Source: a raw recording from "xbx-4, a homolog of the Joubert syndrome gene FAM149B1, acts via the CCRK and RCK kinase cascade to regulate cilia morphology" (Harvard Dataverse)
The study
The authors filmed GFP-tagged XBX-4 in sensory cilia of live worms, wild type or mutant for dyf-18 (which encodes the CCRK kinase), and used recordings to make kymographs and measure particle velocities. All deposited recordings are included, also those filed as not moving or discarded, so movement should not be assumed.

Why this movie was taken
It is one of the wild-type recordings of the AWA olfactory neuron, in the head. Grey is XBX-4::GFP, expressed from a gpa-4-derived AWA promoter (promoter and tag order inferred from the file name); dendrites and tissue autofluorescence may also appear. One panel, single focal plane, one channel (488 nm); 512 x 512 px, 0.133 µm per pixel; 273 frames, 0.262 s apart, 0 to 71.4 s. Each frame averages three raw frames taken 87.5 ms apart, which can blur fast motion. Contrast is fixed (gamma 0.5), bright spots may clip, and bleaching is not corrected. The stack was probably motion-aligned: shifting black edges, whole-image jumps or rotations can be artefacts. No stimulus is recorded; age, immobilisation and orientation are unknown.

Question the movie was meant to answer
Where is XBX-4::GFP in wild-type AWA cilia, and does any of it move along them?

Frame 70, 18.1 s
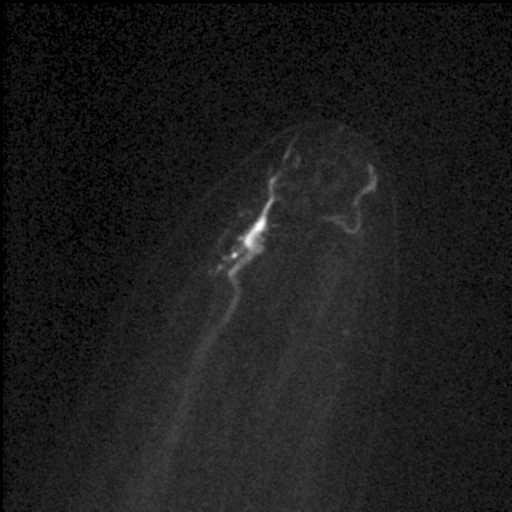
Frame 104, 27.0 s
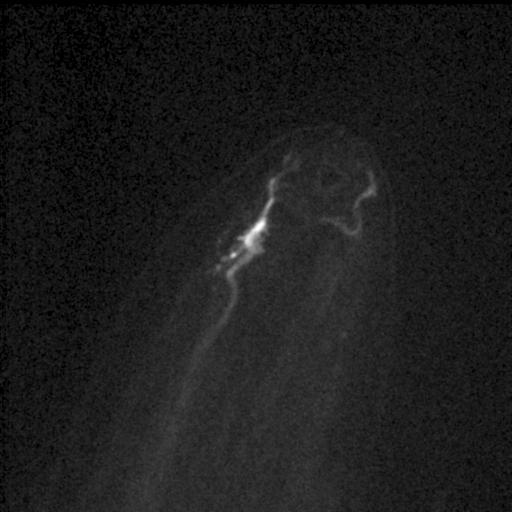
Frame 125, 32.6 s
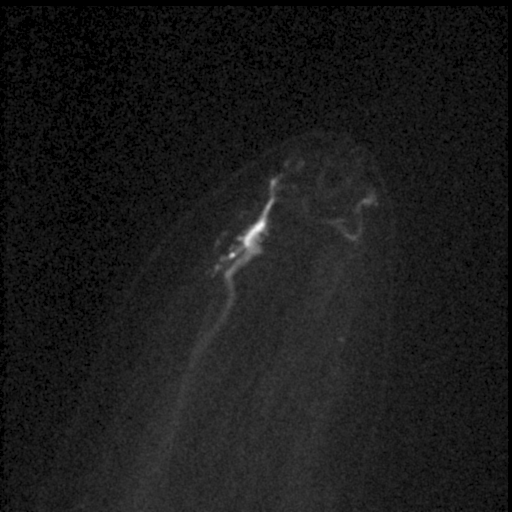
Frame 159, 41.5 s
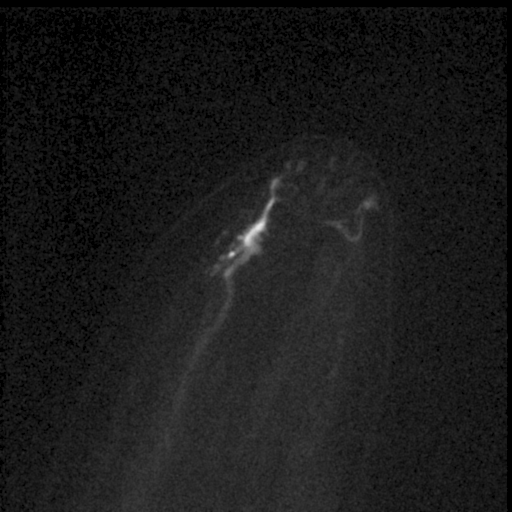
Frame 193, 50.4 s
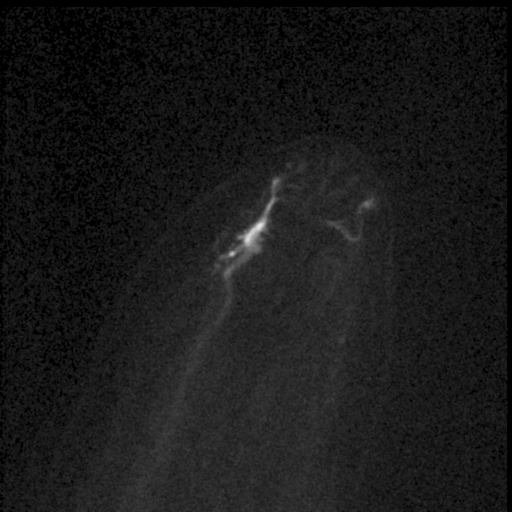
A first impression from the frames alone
A small fraction of XBX-4 slides outward through a much larger standing pool. My full-rate notes record faint crests and gaps, about a tenth of local signal, moving outward at about 0.7 to 0.8 µm/s around 12-15, 20-23 and 29-35 s, and more weakly later. The spaced contact-sheet frames cannot show this. The speed fits kinesin-2-driven anterograde IFT, and the slow head swing does not follow this path. Being carried on IFT trains is inferred. If true, an XBX-4/CCRK regulator enters AWA cilia partly as IFT cargo while most of it is held or diffusing.

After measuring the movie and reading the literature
Cilium protein shows faint outward transport waves
In part of the stalk of a worm smell-sensing cilium, in four of four normal recordings examined, a faint share of the fluorescent XBX-4 signal travels outward at about 0.7 to 0.85 µm per second over a brighter standing background, the usual speed of cilium cargo transport, which is what the authors filmed these cilia to measure.

The tests that would show intraflagellar transport directly, a second-colour train marker and loss of kinesin-2, cannot be run on the movies available here. What follows is movement that is seen, and a mechanism that is inferred.

Seen: in the stalk of the brighter AWA cilium, a faint XBX-4::GFP pattern moves outward at 0.75 µm/s (bootstrap 0.65-0.85), with correlation 0.119 against 0.044 inward and a shuffled 95% limit of 0.041. Outward power is two to three times inward power; off-neuron strips are not like this. A static stalk moved by the measured jitter gives at most 0.022, while injected patterns of 2% or more are recovered. The first reader's tenth is too large as a typical value: about 2-3% r.m.s..

Repeat: 4 of 4 wild-type movies have a stalk segment with outward movement at 0.65-0.95 µm/s above their own motion null, 7 of 13 segments in all. I did not choose segments in advance, and whole-stalk scans are clean in only one movie. One of two dyf-18 movies shows outward movement, so nothing is claimed about genotype.

Averaging: the main movie averages three raw frames, but splitting it into odd and even frames keeps the direction and speed (0.70, 0.80), and wt_090 and wt_093, whose records mention no averaging, show it too. Averaging can blur but not create a direction. Single-plane imaging could hide or mimic change through focus, and the simulation has no focus term. The display transform (gamma, smoothing, 8 bits) was inverted only approximately, which affects the amplitude more than the speed.

Against: two named episodes give faster, imprecise speeds; 51-60 s is more inward than outward; bending is strong in both directions over the whole path; return traffic below 2-3% would be missed.

Best explanation, inferred, 82%: anterograde intraflagellar transport. The speed matches 0.75-0.79 µm/s for trains driven by both kinesins (PMC3112216), and the nearest opened paper finds an IFT-B protein moving in this same stalk (PMC11593760). The nature of the standing pool is untested.

Novelty: the record says XBX-4::GFP movement and velocities in AWA were measured; the paper could not be opened. Left over is an amplitude estimate from one cilium. The finding is a correct reading of a faint signal and is ordinary for this dataset.

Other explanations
1. Head motion, bending, focus or alignment residue: probability 0.06. Simulated lateral and axial motion gives at most 0.043 outward in any wild-type movie, against 0.087-0.125 in the best segments. The simulation does not include focus change. Lateral bending of the stalk ran inward in the segment analysis (-0.55 µm/s) but was large in both directions over the whole path (0.222 out, 0.283 in), so bending alone is not excluded by direction; it is argued against by the simulation and by ridge-following.
2. Noise, filtering, or choice of best segment: 0.03. Shuffles and symmetric injections behave, and the direction agrees in 4 of 4, but segments were selected afterwards.
3. Directed transport that is not IFT (vesicles, membrane): 0.07. Same speed possible; not testable here.
4. Diffusive spreading from the core: 0.02. Lag rises about linearly with distance to 1.4 µm.

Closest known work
Nearest opened paper: PMC11593760: endogenous OSM-6::split-GFP (IFT-B) moves in the wild-type AWA primary stalk and very rarely in branches; movement is abolished in kap-1; osm-3(ts) after upshift. Same compartment and process; different protein; its speeds are in a table I could not read.
Source paper PMC8692433: could not be opened; its record (opened) says XBX-4::GFP particle velocities in AWA were quantified. Same protein, cell and measurement.
PMC3112216 (opened): 0.75-0.79 µm/s anterograde in middle segments for IFT-dynein parts. Same speed; other proteins, and not shown to be AWA in the passages read.
PMC11043347 (opened): trains and cargo entering phasmid cilia. Same process; other cell and proteins.
PMC9391949 (opened): XBX-4 regulates DYF-18; AWA shape. No XBX-4 movement in passages read.
PMC13126320 (opened): xbx-4 mutant behaviour. No XBX-4 movement in passages read.
PMC10281263 (opened): interview mentioning the source paper only.
Left as new: at most an estimate that the moving part is about 2-3% r.m.s. in one cilium.

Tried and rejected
- Own earlier claim that inward traffic is below 2%: withdrawn. Injection into the real data puts the limit at 2-3% (baseline 0.044; 2% gives 0.052-0.079; 3% gives 0.082-0.113).
- Own earlier claim that the wave is restricted to the stalk: narrowed. Two dendrites and the main dense core show no clear outward wave; the main dendrite has weak inward values (0.023-0.028 against null 0.017-0.020). The core is bright and may be clipped or registration-dominated.
- Second AWA in the main movie: 0.65-0.75 µm/s, r 0.055 against null 0.022, but its proximal end is uncertain; not counted.
- dyf-18_001 main process: both-way peak at 5.0-8.3 µm in a check disappears when frames after the jump are removed; counted as no movement.
- dyf-18_001 second process: obvious two-way particles, 0.7-0.9 µm/s away from its anterior end and about 2.6 µm/s back; cilium or dendrite unknown, used only as a visible case for the method.
- wt_093 distal segment: inward 0.065 above its null 0.050; wt_090 off-neuron strip: inward 0.050. Neither explains an outward wave.
- Failed calls: 7 (library argument), 32 (crashed after three movies, so wt_093 has no bootstrap).

